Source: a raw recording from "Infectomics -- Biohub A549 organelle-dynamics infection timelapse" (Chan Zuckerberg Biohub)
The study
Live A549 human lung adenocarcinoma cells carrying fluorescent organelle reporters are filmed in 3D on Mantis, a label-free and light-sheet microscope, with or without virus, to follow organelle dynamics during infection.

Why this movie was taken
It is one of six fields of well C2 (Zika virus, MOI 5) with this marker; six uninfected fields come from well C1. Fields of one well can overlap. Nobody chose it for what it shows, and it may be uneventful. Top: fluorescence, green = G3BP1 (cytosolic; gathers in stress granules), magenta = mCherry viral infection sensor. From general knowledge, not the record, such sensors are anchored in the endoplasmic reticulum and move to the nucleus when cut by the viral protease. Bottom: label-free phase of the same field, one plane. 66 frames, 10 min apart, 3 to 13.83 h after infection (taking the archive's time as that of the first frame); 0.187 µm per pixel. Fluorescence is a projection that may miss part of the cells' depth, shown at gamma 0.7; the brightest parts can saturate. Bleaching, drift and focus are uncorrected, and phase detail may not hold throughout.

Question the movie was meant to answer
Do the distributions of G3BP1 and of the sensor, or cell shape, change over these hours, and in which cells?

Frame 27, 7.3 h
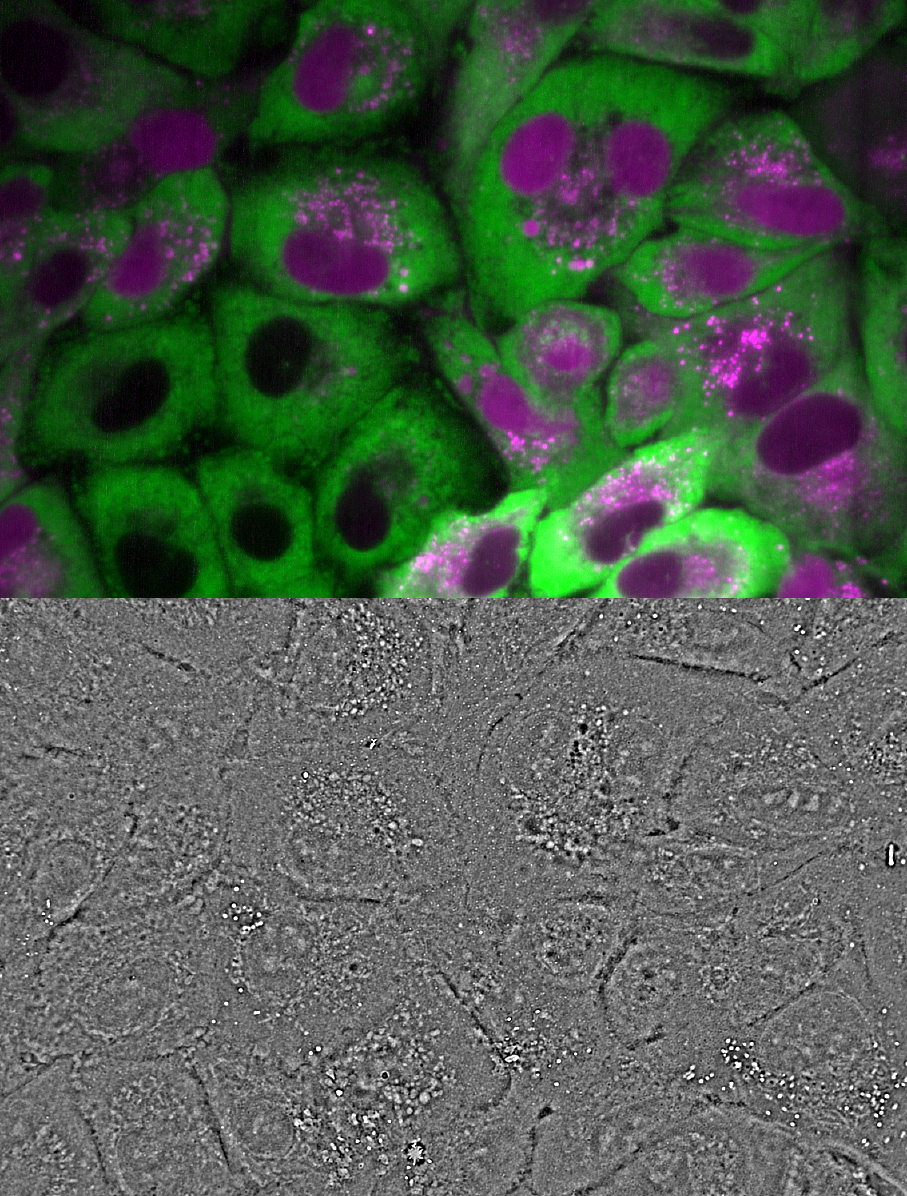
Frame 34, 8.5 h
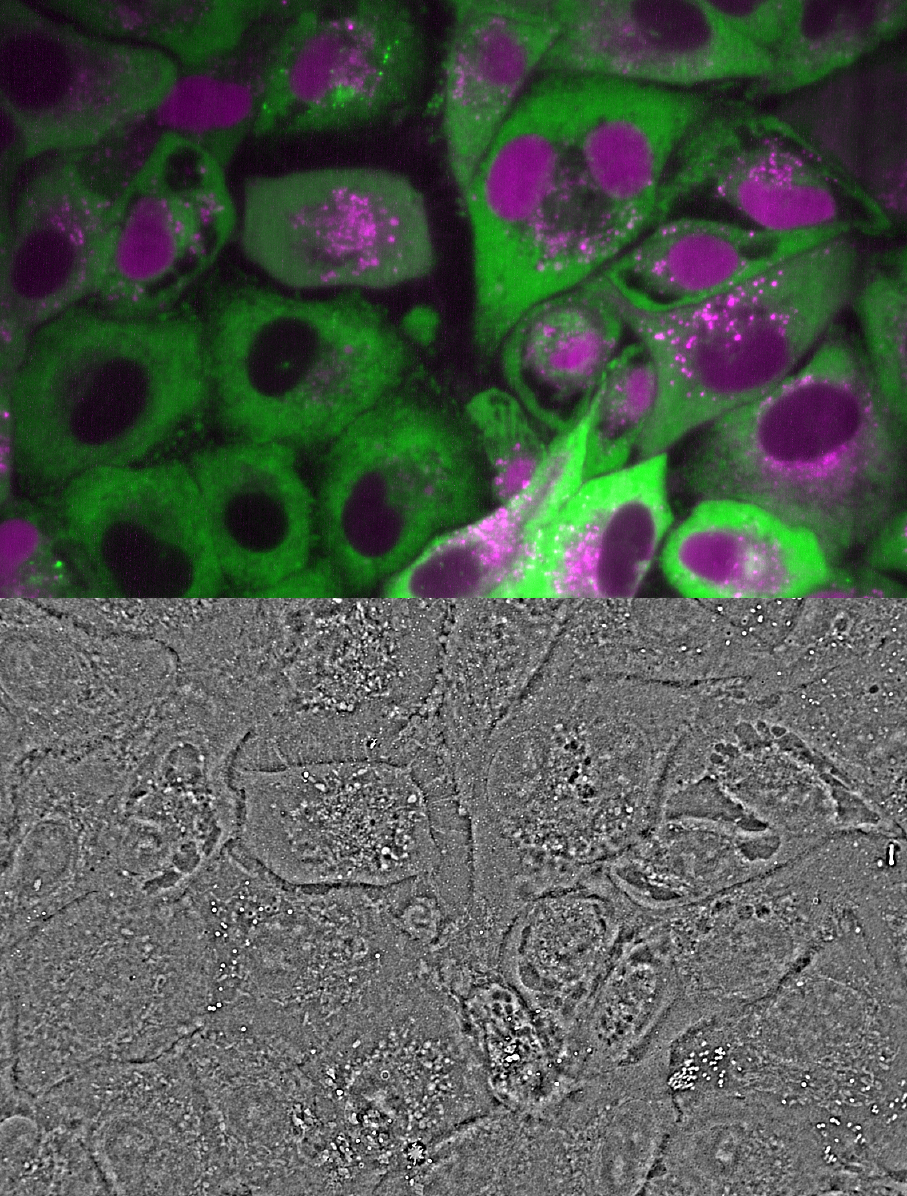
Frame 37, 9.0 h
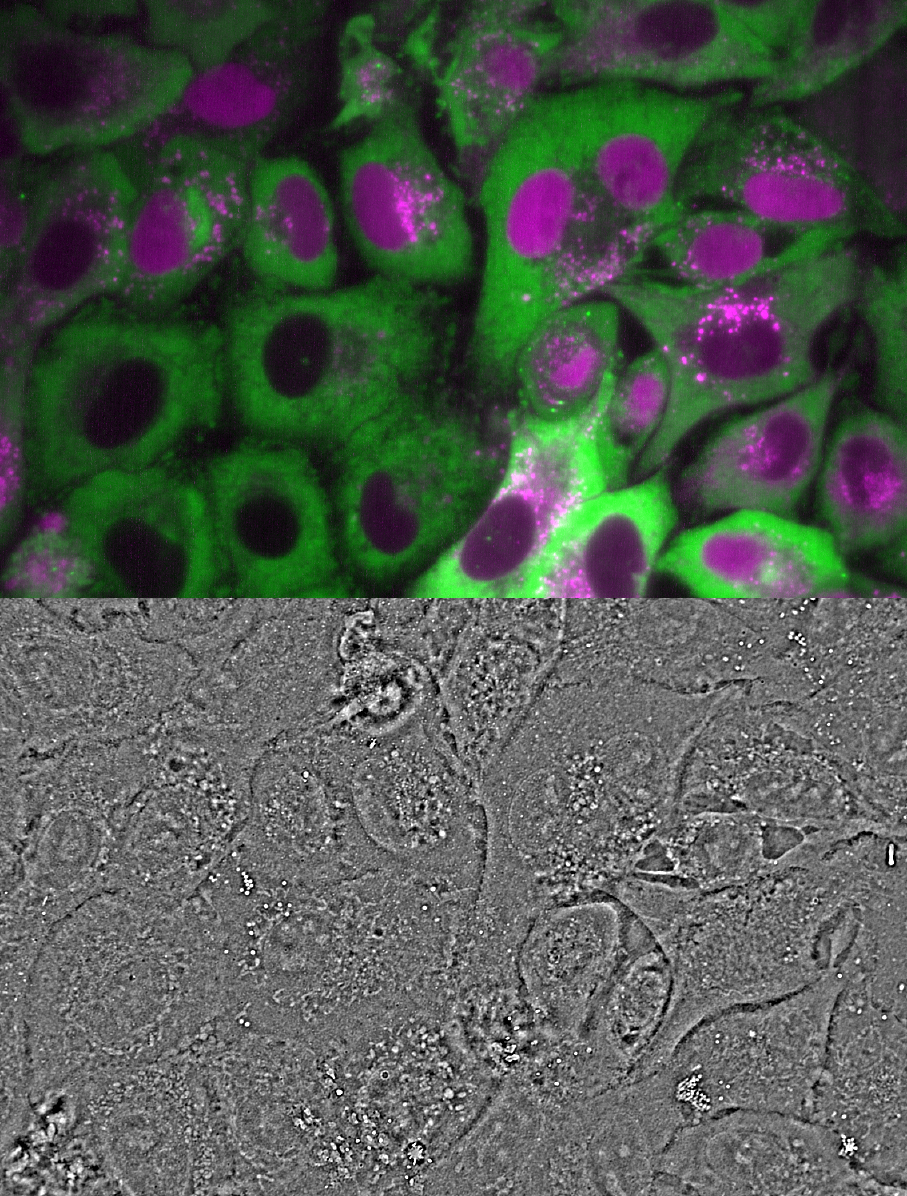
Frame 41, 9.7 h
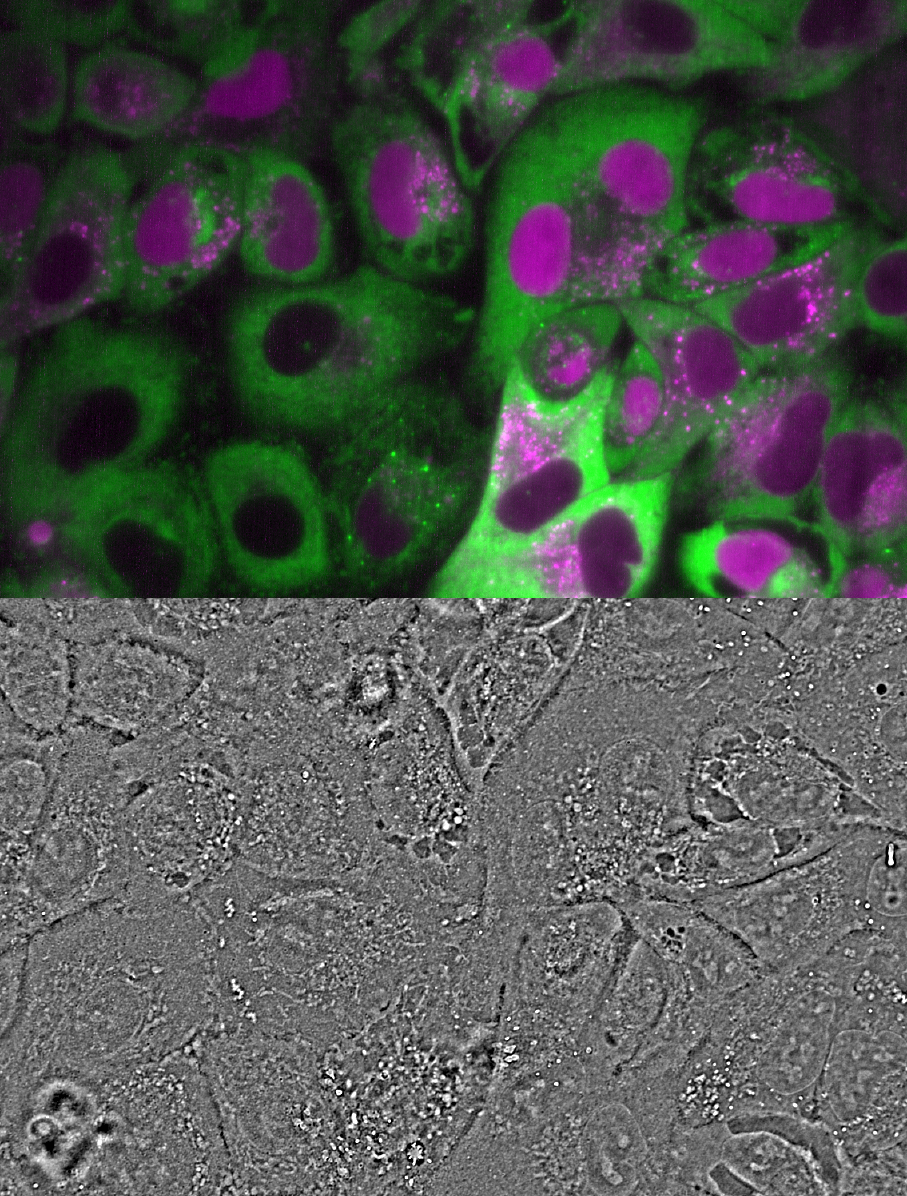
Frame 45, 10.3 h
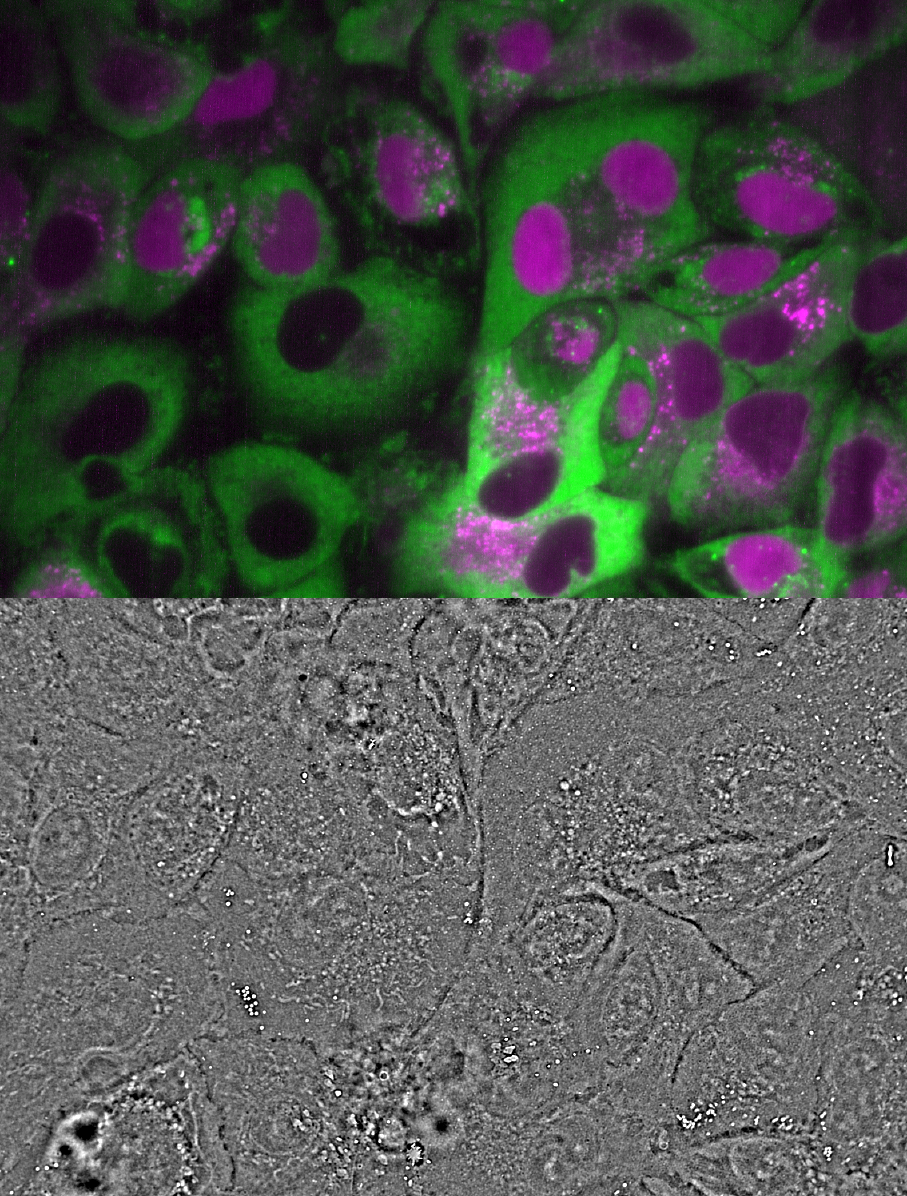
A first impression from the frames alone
A G3BP1-poor territory forms beside the nuclei of the cell with one of the strongest sensor responses. Seen: until about 6.3 h this juxtanuclear zone holds dense sensor puncta. From about 7.0-7.8 h it becomes a persistent dim patch, low in G3BP1 and diffuse sensor, with the remaining puncta displaced to its outer side. It lasts hours, until shortly before death, unlike the sharp-edged vacuoles that open and close elsewhere. Known: flaviviruses rebuild ER beside the nucleus into replication compartments, and Zika also reorganises the cytoskeleton there. Inference: packed membrane may be displacing cytosol, making a visible replication territory in live cells. A thickened Golgi or centrosome region, loss of ER-anchored sensor, or cell thinning could look similar. The notes do not explain this structure.

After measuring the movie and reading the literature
Dim patch beside nuclei predates the infection signal
The dim patch between the two nuclei of one infected cell was already poor in the green protein before the infection sensor responded, and two of two uninfected two-nucleus cells measured have a similar patch; what changed later was loss of the red sensor there as it rose in the nuclei.

First, what could not be tested: there are no 3D stacks, no frames before infection and no stains for Golgi or virus, and only four binucleate cells were measured. Cause is inferred throughout.

One binucleate A549 cell in a Zika-infected well was said to build a G3BP1-poor territory between its nuclei from about 7 h, perhaps a replication compartment. The patch is real, but the G3BP1 deficit is older than that. Relative to bright cytosol it is 0.41 at 4.2 h, 0.28 at 4.8 h, 0.29 at 6.2 h, 0.28 at 7.5 h and 0.20-0.35 at 8.2-9.7 h. Nuclear sensor begins to rise only at about 5.8-6.2 h. The early fall, 0.41 to 0.28, is unexplained and could be cell spreading or infection.

What changes after 6.5 h is the red channel. Zone sensor falls about threefold and puncta leave the core, to 0.01-0.10 against 0.16-0.22 in the outer ring at 8.2-9.7 h. A magenta region becomes a dim one, while staying redder than peripheral cytosol.

Two of two uninfected binucleates measured have a G3BP1-poor zone: 0.25-0.32 in C_1_001001 and 0.39-0.45 in C_1_002001. The first also has a clear core and outer belt of puncta, held for four hours. The second keeps puncta in its core, so clearing is seen in 1 of 2 uninfected and 2 of 2 infected cells; infection may promote it.

The best reading is the ordinary, organelle-crowded cell centre, granular in phase, unmasked as ER-anchored sensor moves to the nuclei. The projection may miss depth and could exaggerate the dimness, but it is the same in the controls, so it does not favour a viral cause.

A replication compartment inside this place is not excluded. Zika builds one around centrosome and Golgi (PMC8699624), and at the MTOC in A549 (PMC13288479). The nearest paper found control regions of similar position and area, distinguished by ER density (PMC10754076): place and area alone do not identify a replication site.

One lead remains. Before death G3BP1 partly re-enters the zone, to 0.46-0.71 here, and one lobe of a second infected cell's zone reaches 0.61-1.36. By eye at least four more cells of C_2_002000 show bright juxtanuclear bodies, none being noticed in uninfected fields. G3BP1 at Zika replication sites is already published (PMC6613768). This rests on one infected well, two measured cells and bodies found by eye; debris or dying-cell change would look alike.

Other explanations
1. Viral replication compartment displacing cytosol (first reader's). For: Zika builds a compact juxtanuclear compartment around centrosome and Golgi (PMC8699624), the place is right, and the core cleared as nuclear sensor rose. Against: the G3BP1 deficit is present before that rise and in 2 of 2 uninfected binucleates. Published compartments are mature in 23% of SNB19 cells at 12 h and rise from 16 h in the ER-reporter study, later than here. About 12% as cause of the deficit; a compartment growing unseen inside the pre-existing zone is not excluded.
2. Thinner cell, overlying body or a projection that misses depth. For: the projection may not span the cell and no 3D data were available. Against: the zone follows the nuclei for about 7 h, has organelle-rich phase texture, and is redder than peripheral cytosol. About 8%.
3. Bleaching, drift or focus. Against: the ratio is taken within each frame, and nuclear red rises. About 3%.
4. Vacuole. Against: no sharp edge; sharp dark holes appear elsewhere in the same cell at frame 49. About 2%.

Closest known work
NEAREST, OPENED: PMC10754076. Zika concentrates ER in perinuclear main replication compartments in live cells; uninfected cells have 'perinuclear similar regions' of similar area (about 22% of the cell), holding 26.7% of ER against 50.9% in infected compartments, with a rise from 16 h. Same: place, and a counterpart in controls. Differs: ER reporter, HeLa in time-lapse captions, no G3BP1.
PMC8699624 (opened): toroidal Zika viroplasm around centrosome and Golgi with bean-shaped nuclei; mature in 23% of cells at 12 h, 79% at 24 h. Differs in cell line, time and markers.
PMC13288479 (opened): in A549, Zika replication vesicles cluster at the MTOC in an aggresome-like vimentin cage. Same cell line; immunofluorescence.
PMC6613768 (opened): G3BP1 colocalises strongly with dsRNA/NS5 replication sites in Zika-infected cells. Opposite to a G3BP1-poor territory; nearest known result to the late infilling.
PMC9640912 (abstract only): live ER reporter released by dengue protease.
PMC10830107 (abstract only): G3BP1 condensation of viral RNA correlates with disrupted replication organelles.
PMC8435300 (abstract only): EM of Zika factories with deranged ER.
LEFT AS NEW: for the dim zone, nothing. For late infilling, only its possible live order in time.

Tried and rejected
Automated zone area: rejected, nuclei merged with the zone in several frames. Averaging two cytosol references: some lay in thin cytoplasm or on a nucleus and raised the ratio, so a check used the brighter and a jitter test; the two uninfected binucleates are therefore not measured with identical references. A second nuclear pair in C_1_002001 (frame 52, ratio 0.47) was dropped as a binucleate because a boundary appears between the nuclei by frame 60. Puncta threshold bias: with a threshold relative to local red, core stayed below outer in the control at all five times and in infected frames 28-46 and 49, and equal at frame 48. Local exclusion of sensor: rejected. Puncta clearing as strictly infection-specific: rejected by 1 of 2 uninfected cells, but a frequency difference remains open.

